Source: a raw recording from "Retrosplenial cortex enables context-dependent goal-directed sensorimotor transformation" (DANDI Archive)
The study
Thirsty head-fixed mice lick for water within 1 s of a brief whisker deflection, rewarded only in one of two background noises; licking after a tone is always rewarded. The authors ask how context changes cortical activity flow from sensation to movement. In some sessions a blue laser is aimed at one cortical site per trial to excite inhibitory neurons.

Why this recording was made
One of many sessions combining imaging and local silencing. Awake mouse PB187 (VGAT-ChR2 inferred), left dorsal cortex through the skull, widefield, cells unresolved. One dF/F panel: brighter jRGECO1a means more population calcium, but blood volume, movement and laser-light artefact also alter it. Anterior right, lateral up, midline along the bottom; top right corner outside the brain. Background: pink noise (whisker rewarded). Four 5 s trials are joined, so the picture jumps every 5 s. Whisker 1.0 s, no lick; tone 6.0 s, no lick; tone 11.0 s, lick ~11.4 s, water; whisker 16.0 s, lick ~16.4 s, water. Laser lasts 1 s from each stimulus: off-left control site (1.0, 16.0 s); x 38%, y 17% (6.0 s); x 38%, y 74% (11.0 s). Each frame averages 5 raw frames (0.1 s); smoothed, 25th percentile subtracted, scale -2.0 to +8.7%, no haemodynamic correction; pixels 27.8 µm.
Question: where and when does cortical brightness change around each stimulus, laser pulse and lick, if at all?

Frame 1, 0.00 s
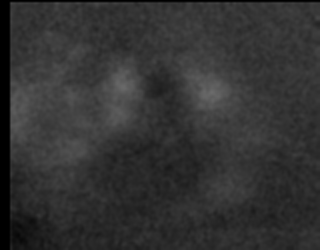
The system is the left dorsal cortex of an awake mouse, where sensory, association and motor areas lie side by side. Excitatory neurons spread activity between these areas, and local inhibitory neurons restrain it. In other work, a whisker deflection first excites primary and secondary whisker somatosensory cortex, then motor, parietal and limb/trunk areas (PMC8285666), and licking recruits frontal and tongue-jaw motor areas. Tones enter through auditory cortex, which lies toward the lateral posterior part of this view. jRGECO1a reports the pooled calcium of many neurons and their processes, mixed here with uncorrected blood-volume changes. Blue light should drive ChR2 in inhibitory neurons and so silence their excitatory neighbours, testing whether each site is needed to turn a stimulus into a lick.

One second before the whisker stimulus, the cortex is already unevenly active, though weakly. Two mid-lateral patches, one further anterior, are modestly brighter than the darker cortex between them, and a fainter patch lies posteriorly; the medial cortex is mostly dim. With no stimulus or laser yet, this is probably ongoing activity linked to arousal or small movements, perhaps with a vascular contribution. The more posterior patch could be whisker or neighbouring somatosensory cortex, but one frame cannot identify it; a time-locked whisker response would help.

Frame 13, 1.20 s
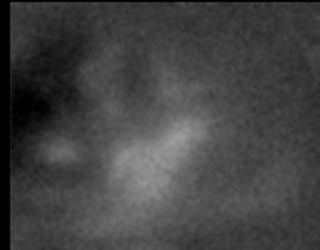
Between 1.0 and 1.2 s, within about 0.2 s of whisker deflection, the cortex moves from patchy background activity to a stronger, broader response. By 1.1 s small foci sharpen near the approximate positions of primary and secondary whisker somatosensory cortex, rising about 1% above the pre-stimulus level. They sit among ongoing patches that had waxed and waned there, so this is probably, but not certainly, a weak whisker volley. A small posterior spot also appears.

By 1.2 s medial-central cortex takes over, brightening to about 3.5% in an oblique band running anterolaterally, with a fainter anteromedial rise. The band probably includes limb and trunk sensorimotor cortex, driven by a body movement or arousal accompanying the stimulus, though area positions are only approximate.

Posterolateral cortex dims from about 0.8 s, before the laser, and reaches its darkest at 1.0-1.2 s. The laser targets an off-brain control site, yet in another mouse the same control pulse darkened posterior cortex within 0.1 s without any stimulus. Some spread of light or inhibition may therefore deepen a fall that ongoing activity began. No lick occurs, so this activation alone does not reveal a movement command.

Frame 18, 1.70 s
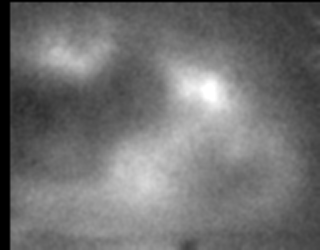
The cortex shows a second, wider activation about 0.6-0.7 s after the whisker deflection, too late for a first sensory volley. The medial-central response persists, concentrating in its medial part. An anterolateral patch emerges by 1.4 s, holds, then surges at 1.7 s to become the brightest area. An arc of anteromedial cortex and much of the medial cortex rise with it.

This suggests renewed network drive from a face or limb movement or an arousal shift. The anterolateral patch lies close to the approximate tongue-jaw somatosensory position, so it is probably orofacial sensorimotor cortex. No lick is recorded, so strong, spreading activity does not by itself mean a lick.

Lateral posterior cortex reverses from dark to bright, faintly at 1.6 s and clearly at 1.7 s, possibly including auditory or association areas. The laser is still on, so if control-site light had inhibited this cortex, the new drive overcomes it. A narrow strip along the posterior midline brightens only around 1.3-1.4 s; its shape fits a midline vessel or brain motion as well as neural calcium.

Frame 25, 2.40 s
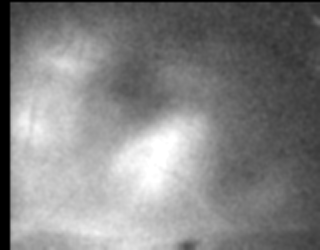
Cortical activity shifts backward and medially, more than a second after the whisker deflection and still without a lick. The anterolateral patch fades from 1.8 s and is faint by 2.3 s, along with the anteromedial arc. The medial-central area strengthens from 1.9 s into an oblique wedge, brightest at 2.4 s. This handover suggests a changing body movement or continued arousal, probably engaging limb and trunk sensorimotor cortex.

Posterior cortex, dark until 1.8 s, brightens gradually and gains a focal peak at 2.4 s; it probably includes visual and, medially, retrosplenial areas, which movement and arousal modulate in other mice. The rise starts by 1.9 s, before laser offset at 2.0 s, so offset alone cannot explain it, though release may add to it. Increased blood volume would more likely darken the image, though brain motion could contribute near the vessel-like dark line and the midline strip. Posterolateral cortex dips near 1.9-2.0 s, then recovers. Mid-lateral cortex also rises, but only to about half the medial-central level, with a dimmer core, so the brightening is widespread yet uneven.

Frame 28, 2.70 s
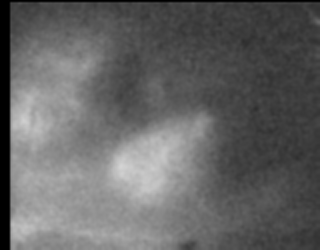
The cortex is now winding down from its post-stimulus activation. The medial-central area dims steadily from 2.4 to 2.7 s but remains the brightest region, while posterior and medial cortex fade with it and mid-lateral and anterior cortex darken further. Excitatory drive is probably falling as a movement or arousal episode ends, with inhibition helping to restrain the network. Calcium clearance and slow jRGECO1a decay would smooth the fall, so firing may have dropped earlier. Delayed blood-volume increases could also add to such widespread dimming.

The decline is not uniform: within the medial-central area, the peak lies toward its anterolateral side at 2.5 s and its posterior tip at 2.6 s, before evening out. This hints at shifting activity among neighbouring limb or trunk populations, but is too brief to establish a travelling wave. The laser ended at 2.0 s, so its offset does not directly explain this fade. The posterior midline strip nearly vanishes at 2.5 s and faintly returns by 2.7 s, favouring brain motion or a vessel over sustained neural activity.

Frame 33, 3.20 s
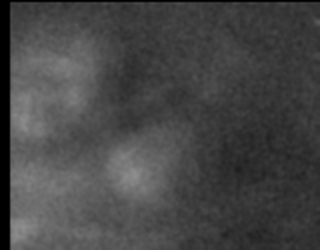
The medial-central population gets a brief second boost before it quiets, so the winding-down is not one smooth decline. This area brightens slightly and sharpens at 2.8-2.9 s while posterior cortex already fades, suggesting local drive there, perhaps from a small limb or trunk movement, rather than a cortex-wide rise. It then falls steeply from 3.0 to 3.1 s and more slowly to 3.2 s. Its anterolateral tip fades earliest, leaving a weak posterior core.

Posterior and medial cortex dim over the same period, so a shared drop in arousal or movement drive probably contributes. The fall is quick for jRGECO1a, whose calcium signal usually decays over several hundred milliseconds, so delayed blood-volume increase may add to it. A very faint anterior-lateral patch appears by 3.1-3.2 s, probably ongoing activity, since no stimulus, laser or lick occurs now.

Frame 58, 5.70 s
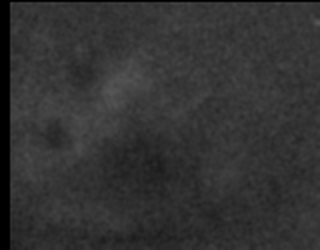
The first trial ends with cortical activity falling patchily, not settling smoothly. By 3.6 s the medial-central response is gone, and two posterior territories, one central and one near the midline, are briefly very dark, suggesting a local lull in firing, perhaps deepened by blood volume. Medial-central cortex faintly returns by 4.0 s, reaching about 1.8%, and is gone again by 4.4 s, while small mid-lateral patches appear and shift through 4.9 s, probably ongoing activity.

The midline strip is now sustained from 3.6 to 4.9 s and joined by fine branching lines, strengthening a vascular reading: probably the sagittal sinus and its tributaries. Delayed oxygenation after activity could brighten veins, though vessel constriction or slight motion could too.

A new trial starts at 5.0 s, so the loss of strip and posterior glow is not a continuous change. Before the tone, cortex is quiet except for a weak, shifting mid-lateral band, with medial-central cortex dark.

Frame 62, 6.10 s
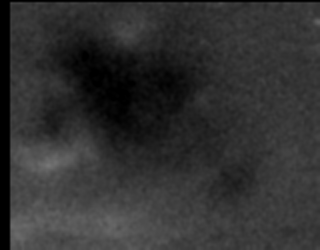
Mid-lateral and central cortex falls abruptly quiet as the tone and laser arrive, a clear candidate for local silencing. Through 5.9 s a weak ongoing patch drifts anteromedially across this cortex. Broad dimming engulfs it in the 6.0 s frame, and by 6.1 s a deep dark area extends posteriorly, medially and anteriorly from the laser site, covering the approximate positions of primary and secondary whisker somatosensory cortex. ChR2-driven inhibitory neurons are probably shutting down nearby excitatory cells and the areas they drive; in other VGAT-ChR2 mice, such inhibition spreads 1 mm or more beyond the light (PMC6892606). A small separate dark spot lies in anteromedial cortex near whisker motor cortex, as expected if a connected area lost that input.

The tone alone is an unlikely cause, since a tone with only control-site laser brightened this lateral cortex in another session from this mouse. The laser did not darken cortex at onset in a mouse with a calcium-insensitive marker, which argues against a simple light or movement artefact. The faint bright patch at the target is a light artefact of jRGECO1a, not firing.

Meanwhile posterior cortex strengthens a patch already present at 5.8 s, and posteromedial cortex brightens broadly, perhaps through tone-evoked arousal or movement, so the dimming is not global.

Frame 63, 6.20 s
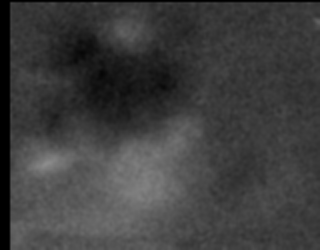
Medial-central cortex becomes active about 0.2 s after the tone, while the lateral cortex beside the laser site stays suppressed. At 6.1 s this region was near baseline; by 6.2 s it forms a broad area at about 3%, with an arm reaching anterolaterally. A similar oblique band appeared 0.2 s after the whisker stimulus, so the response is not whisker-specific. It probably reflects a shared startle, arousal or body movement, engaging limb and trunk cortex, and it does not lead to a lick here either. If the lateral darkness is silencing, that silencing does not prevent this response.

The dark zone loses its medial part but persists laterally, consistent with sustained inhibition partly offset by new drive. The bright patch at the target grows further, as expected from blue-light photoswitching of jRGECO1a, which raises its fluorescence without a calcium change (PMC13167472). The anteromedial dark spot lightens with the cortex around it but remains darker than its surround, so lost input from the silenced territory remains possible there. The focal posterior patch sharpens.

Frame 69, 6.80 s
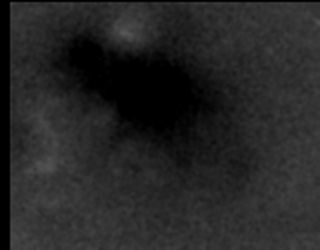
The medial-central response to the tone is brief, and a deepening suppression beside the laser site outlasts it. Medial-central cortex peaks around 6.3 s, narrows to an oblique band by 6.4 s, then falls quickly and is nearly gone by 6.7 s. After the whisker stimulus it persisted and a second activation followed. Here, inhibition may cut recurrent drive short, or the mouse may simply have moved less; one trial cannot separate these.

The lateral dark zone first contracts, then deepens from 6.5 s, just as the medial-central response collapses. It spreads anteromedially by 6.8 s, reaching the bottom of the display scale over about a quarter of lateral cortex, so its true depth is hidden. This timing suggests that tone-evoked drive had been offsetting sustained inhibition and that its loss unmasks the silencing. Calcium clearance, or vessel dilation driven by interneurons as in other work (PMC7174996), could deepen it further. The light artefact at the target persists but dims slightly.

Posterior cortex loses its focal peak, while a faint strip extends laterally from it, so some activity there continues.

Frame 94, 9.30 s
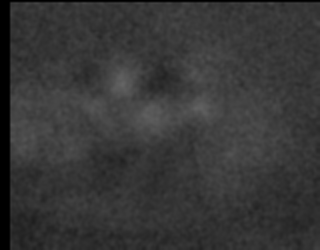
The cortex is released from suppression around laser offset and returns to weak, patchy ongoing activity. The deep lateral dark zone at 6.8 s lasts to the 7.0 s frame, has largely lifted by 7.1 s and is almost gone by 7.2 s, leaving faint dark remnants along its anterior side. Inhibitory neurons probably stop being driven as the light ends at 7.0 s, so their excitatory neighbours fire again. So fast a recovery shows that blood volume cannot be the main source of the darkness, since it would usually take longer to clear. The light artefact at the target fades too.

Between 7.6 and 8.0 s, previously suppressed mid-lateral cortex becomes modestly brighter than its surroundings. This could be mild rebound, which follows such inhibition in other mice (PMC6892606), but the patches then shift and split through 9.3 s, much like the drifting activity before the tone. No second broad wave like the one after the whisker stimulus appears, and no lick occurs.

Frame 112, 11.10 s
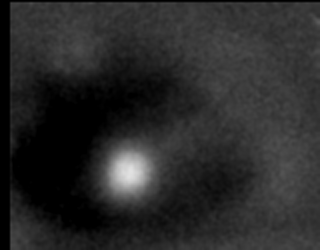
Cortex is abruptly suppressed within about 0.1 s of tone and laser onset, more deeply and widely than in the previous trial. In the 11.0 s frame dimming reaches across most of the cortex, including frontal areas, while the laser spot is only beginning to brighten. By 11.1 s frontal cortex has recovered, and a deep dark zone remains around the target, extending mainly posteriorly with lateral and anteromedial arms.

The dark zone and bright spot have both moved with the target, so both now look laser-linked rather than tone-evoked. ChR2-driven inhibitory neurons are probably silencing nearby excitatory cells, with connected areas losing drive. Blood volume would usually respond more slowly, and an on-brain laser pulse produced no such dark zone in a mouse with a calcium-insensitive marker. The compact spot is a light artefact of jRGECO1a, so it does not show local excitation. No lick has occurred yet.

A new trial began at 10.0 s. Its medial-central area was broadly active at 10.2 s, then fragmented and quieted by 10.8 s, all before the tone. This region can therefore activate without a cue, supporting movement or arousal as its driver.

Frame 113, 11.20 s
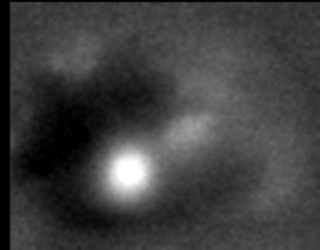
Central cortex just anterolateral to the laser site becomes active about 0.2 s after the tone and roughly 0.2 s before the recorded lick, despite nearby suppression. A compact oblique patch appears where cortex was dim at 11.1 s, and surrounding central, anterior and anteromedial cortex brightens slightly. This is the third response at this delay. The first two came without licks, so it again probably reflects startle, arousal or body movement, although early lick preparation could contribute. It looks smaller than after the previous tone, perhaps because inhibition blocks its more medial, posterior part, but the bright target could also hide that part.

Suppression persists posteriorly but eases along its lateral and anteromedial arms, as renewed drive probably offsets lost excitation. The target spot passes the top of the scale, as expected if photoswitched jRGECO1a builds up under continuing blue light (PMC13167472). A faint posterolateral patch that appeared at 11.1 s also strengthens, about 2% above its pre-tone level. It lies near the approximate position of auditory cortex, so it is possibly an auditory response to the tone.

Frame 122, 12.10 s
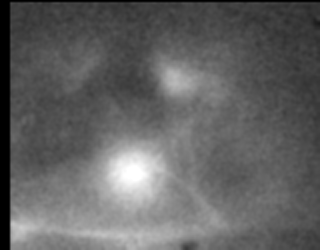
The cortex shifts into a licking state while the laser site is still suppressed, so silencing that site does not stop this tone-evoked lick. An anterolateral focus near tongue-jaw somatosensory cortex is already present at 11.3 s, just before the lick recorded at about 11.4 s. As the central patch weakens and spreads, this focus strengthens within a broad anterior-anteromedial arc to 11.6 s, then persists and narrows by 12.1 s. It is probably orofacial sensorimotor cortex, driven first by mouth movement or lick preparation, then by tongue and jaw movement and feedback. A similar patch arose without a lick in the first trial, so it is not lick-specific.

Suppression stays deep until 11.7 s and eases from 11.8 s, before laser offset, perhaps as movement or reward drive offsets inhibition. It then clears in one step at 12.1 s: mid-lateral and central posterior cortex, away from the midline vessels, gain about 1.5-2% within 0.1 s of offset. This is consistent with release of excitatory cells. The target artefact shrinks but outlasts the light, as a photoswitched sensor would. The midline strip and branching lines return from 11.8 s, probably vessels revealed by licking-related brain motion or blood changes, which may add to the posteromedial brightening.

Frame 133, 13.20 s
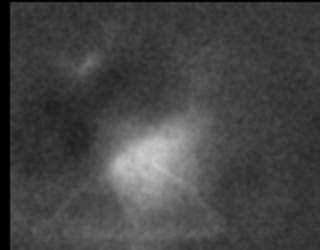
The cortex leaves its licking pattern, and medial-central cortex, including the site just silenced, becomes the main active region. The round laser artefact flattens by 12.3 s, 0.3 s after laser offset, and gives way by 12.5 s to an oblique wedge reaching anterolaterally. Excitatory cells there have probably escaped inhibition, joined by limb or trunk movement drive. The anterolateral patch fades over 12.5-12.8 s, probably as orofacial drive falls, although lick timing after the first lick is unknown. A similar handover followed the unlicked whisker trial, so it needs neither recorded licking nor this laser site.

A posterolateral patch near the approximate position of auditory cortex peaks at 12.4-12.5 s and shrinks to a streak, perhaps transient auditory or association activity. The wedge dims slowly but persists at 13.2 s, while mid-lateral cortex darkens, possibly with added blood volume.

The midline strip dims at 12.3 s, returns strongly at 12.5 s and almost vanishes by 13.2 s, favouring brain motion over slow blood changes.

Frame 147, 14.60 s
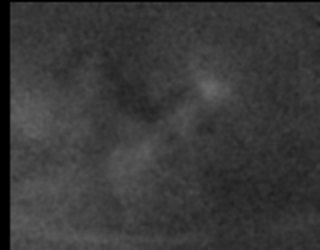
The cortex winds down after the tone trial, about 2 to 3.5 s after the recorded lick and with no laser or stimulus. The medial-central wedge dims from 13.2 to 13.9 s, rises briefly in its medial part at 14.1 s, and is a faint remnant by 14.6 s. Its limb or trunk drive is probably ending in bouts, much like the stuttering decline in the first trial, so earlier silencing is not needed to explain this pattern.

Posterior cortex goes the other way: its dark zone fills in by 13.7 s, and a weak glow at the posterior edge lasts past 14.4 s, perhaps visual or association activity. The posterolateral streak disappears by 13.9 s, while a small anterolateral patch comes and goes, leaving a weak focus at 14.6 s, probably ongoing activity.

The midline strip and branching lines return abruptly at 13.4 s, favouring motion, but fade slowly afterwards, so vascular change probably contributes too.

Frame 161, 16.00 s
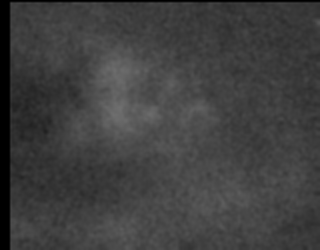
The cortex stays in weak, drifting ongoing activity across the trial change, then whisker cortex responds as the stimulus arrives. At 14.8 s the medial-central remnant has gone and a pair of mid-lateral patches is active. The jump at 15.0 s breaks continuity.

In the new trial, a posterior territory is dark at 15.1 s, darkest at 15.3 s and recovered by 15.8 s, with no laser or stimulus. This is probably a local lull in firing. Focal darkness alone therefore does not prove silencing; its timing and its movement with the target remain the stronger evidence.

In the 16.0 s frame, whose averaged interval extends past onset, mid-lateral cortex brightens by about 1-2%, most at the approximate positions of primary and secondary whisker somatosensory cortex. Medial-central cortex has barely changed. This is probably the first whisker-evoked volley: the same pattern opened another whisker trial from this mouse with the same control laser, but not the matching tone trial. Nearby ongoing patches and a patch further anterior add some uncertainty. Posterior cortex dims slightly alongside, as at the first whisker onset, perhaps because control-site light or inhibition spreads to it.

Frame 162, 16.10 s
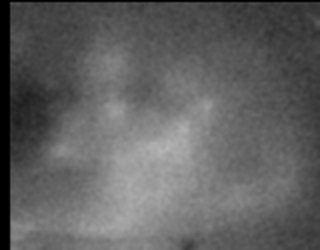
The cortex passes from a local whisker response to a broad one within 0.1-0.2 s of deflection, some 0.3 s before the recorded lick. Primary and secondary whisker somatosensory cortex keep rising, to about 4% and 3%, as a diffuse lateral patch and a small focus close to their approximate positions. This supports a whisker volley that began in the 16.0 s frame.

Medial-central cortex, dim at 16.0 s, becomes a wide oblique band from the posterior midline to an anterolateral tip, and an anteromedial arc rises with it. Much of this probably reflects startle, arousal or body movement, as similar bands arose after tones and without licks. Spread from whisker cortex to whisker motor cortex, or early lick preparation, could contribute to the anteromedial arc.

The band includes the site silenced in the previous trial, where only a compact anterolateral part of this response was visible, fitting inhibition (or the bright target) having removed or hidden the rest.

A sharper posterior spot resembles the one in the first whisker trial. Lateral posterior cortex stays dark despite the off-brain laser. Similar control-site pulses darken posterior cortex in another mouse, so some spread of inhibition is possible.

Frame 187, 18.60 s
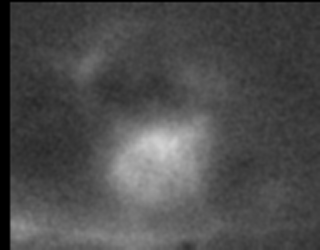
The cortex moves from a whisker-triggered response through licking to sustained medial-central activity. The whisker areas fade first, primary whisker cortex falling from about 4% to 1.4% by 16.4 s. The oblique medial-central band instead grows, peaking at 16.2-16.3 s before the recorded lick. An anterolateral focus near tongue-jaw somatosensory cortex also appears by 16.2 s, then strengthens at 16.5 s, just after the lick, with an anteromedial arc. It could reflect lick preparation or early mouth movement, then drive and feedback while the mouse drinks.

By 16.9-17.0 s the band has contracted to a round medial-central focus, while the anterolateral patch narrows but lasts to 17.4 s. Medial-central cortex dips at 17.4 s, then surges past the top of the scale at 17.8 s as the anterolateral patch fades, suggesting a handover to limb or trunk movement. It remains active but weaker at 18.6 s. The laser was off-brain and ended at 17.0 s, so neither focus nor surge needs local silencing or rebound.

A posterolateral patch near auditory cortex peaks near 18.2 s, possibly auditory or association activity. The midline strip and its branches peak at 17.8 s, so motion or blood oxygenation may inflate the surge, but the medial-central area outlasts them.

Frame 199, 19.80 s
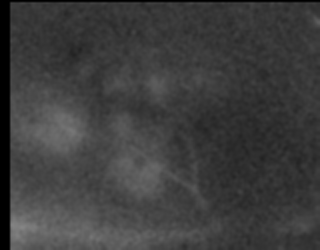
Medial-central cortex winds down about 2 to 3.5 s after the recorded lick, with no laser or stimulus, and activity shifts to posterior cortex at the end. The active area first loses its anterolateral part, leaving a round medial core by 19.4 s. That core brightens slightly at 19.6 s and is weak by 19.8 s. Limb or trunk drive is probably ending in bouts, as in the earlier trials, so this pattern needs neither local silencing nor its release.

Between 19.6 and 19.8 s a posterior patch, perhaps visual cortex, lights up beside territory that had been dark, while the posterolateral streak vanishes and small mid-lateral patches emerge. This abrupt switch suggests renewed ongoing activity, perhaps with an arousal or movement change.

The midline strip peaks near 19.2 s, nearly vanishes at 19.6 s and partly returns, but fine branching vessels remain visible throughout the later fade. Motion and blood changes therefore probably both contribute, and blood volume may deepen the decline.

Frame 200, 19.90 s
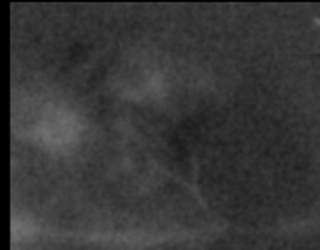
Medial-central cortex finally falls quiet about 3.5 s after the recorded lick, leaving weak ongoing activity elsewhere. Its faint core at 19.8 s almost vanishes by 19.9 s, and a patch of cortex just anterolateral to it darkens. Limb or trunk drive has probably ended. A loss within 0.1 s is quick for jRGECO1a calcium decay, however, so brain motion or blood change may contribute, and earlier remnants revived after similar dips.

The fade is not global. The posterior patch, perhaps visual cortex, persists with only slight dimming, supporting sustained ongoing activity there over a one-frame flicker. The separate mid-lateral patches partly join into one broader area with no stimulus. Unlike the response to the last whisker deflection, this leaves the approximate primary and secondary whisker sites near baseline, so it is probably ongoing activity. The midline strip and branching vessels remain faintly visible as the core disappears, so the two signals are at least partly separate.

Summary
Sensory, association and motor areas exchange excitation across dorsal cortex, while inhibitory neurons restrain it. Weak patches drifted between events (0.0, 9.3, 14.6 s), probably ongoing activity. Whisker deflection probably first excited primary and secondary whisker somatosensory cortex, clearly at 16.0-16.1 s and weakly at 1.0-1.1 s. Medial-central cortex then brightened, as it did within about 0.1-0.2 s of all four stimuli (1.2, 6.2, 11.2, 16.1 s), probably mainly through startle, arousal or body movement.

In the first trial, a second wave peaked anterolaterally at 1.7 s without a lick, then medial-central activity peaked at 2.4 s and dwindled in bouts. At the two on-brain laser sites, darkness began in the onset frames (6.0, 11.0 s) and moved with the target, as expected if ChR2-driven inhibitory neurons silenced their neighbours. It largely lifted by 7.1-7.2 s at the first site; at the second it eased from 11.8 s and cleared at offset, by 12.1 s.

Both licked trials engaged anterolateral cortex from just before the recorded lick, with anteromedial cortex (11.3-12.1 and 16.2-17.4 s), probably for tongue and jaw movement. Medial-central activity dominated by 12.5 and 17.8 s. By 19.9 s that activity had almost gone.

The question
The movie answers partly. Where and when brightness changed is clear: whisker somatosensory cortex at whisker onset (16.0-16.1 s, weakly 1.0-1.1 s); medial-central cortex after every stimulus; dark territory around the two on-brain targets (6.0-7.0, 11.0-12.0 s); and anterolateral and anteromedial cortex around and after licks. The bright spots at the targets are light artefacts of jRGECO1a.

Cause is less clear. The whisker volley gains support from another whisker trial in this mouse and its absence in a matching tone trial. The first trial's unlicked 1.7 s wave shows that the anterolateral pattern is not lick-specific. Silencing is likely: laser pulses produced no such onset darkness with a calcium-insensitive marker. The off-brain pulses are not a perfect control, because they darkened posterior cortex in another mouse without any stimulus; that may contribute here at 1.0-1.2 and 16.0-16.4 s. The second on-brain site was not required for this lick. Four trials with differing stimuli, sites and outcomes cannot separate these causes, or show context effects, since all used one background.

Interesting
1. Anterolateral activity faded while medial-central activity grew, with or without a lick (1.7 to 2.4, 11.6 to 12.5, 17.4 to 17.8 s). Medial-central cortex had also responded first, and the two overlapped, so this is a shift in balance rather than a simple relay. It could be a sequence of face, then limb or trunk movement, or an arousal pattern. I am confident of the late shift, unsure of the cause. Face and body video, with precise area maps, would test it.

2. Laser-linked darkness was lopsided, and at the first site it deepened until 6.8 s as the medial-central response collapsed. Fading tone-evoked drive may have unmasked sustained inhibition, which in other mice spreads 1 mm or more (PMC6892606); a slower vascular part could add to it. Its lifting within 0.1-0.2 s of offset argues against blood volume as the main cause. Moderate confidence. Laser trials in jRGECO1a mice without ChR2, haemodynamic correction and electrode recordings at the dark edges would separate these.

3. The midline strip and fine branches brightened repeatedly, often during or after strong activity (1.3, 3.6-4.9, 11.8, 17.8 s), and persisted at 19.9 s. They are probably the sagittal sinus and tributaries, changed by motion and oxygenation. A mouse with a calcium-insensitive marker also brightened by about 4% along the midline around licks, so calcium is not needed. Confidence is high that they are vessels, low on mechanism. Reflectance imaging with motion tracking would test it.

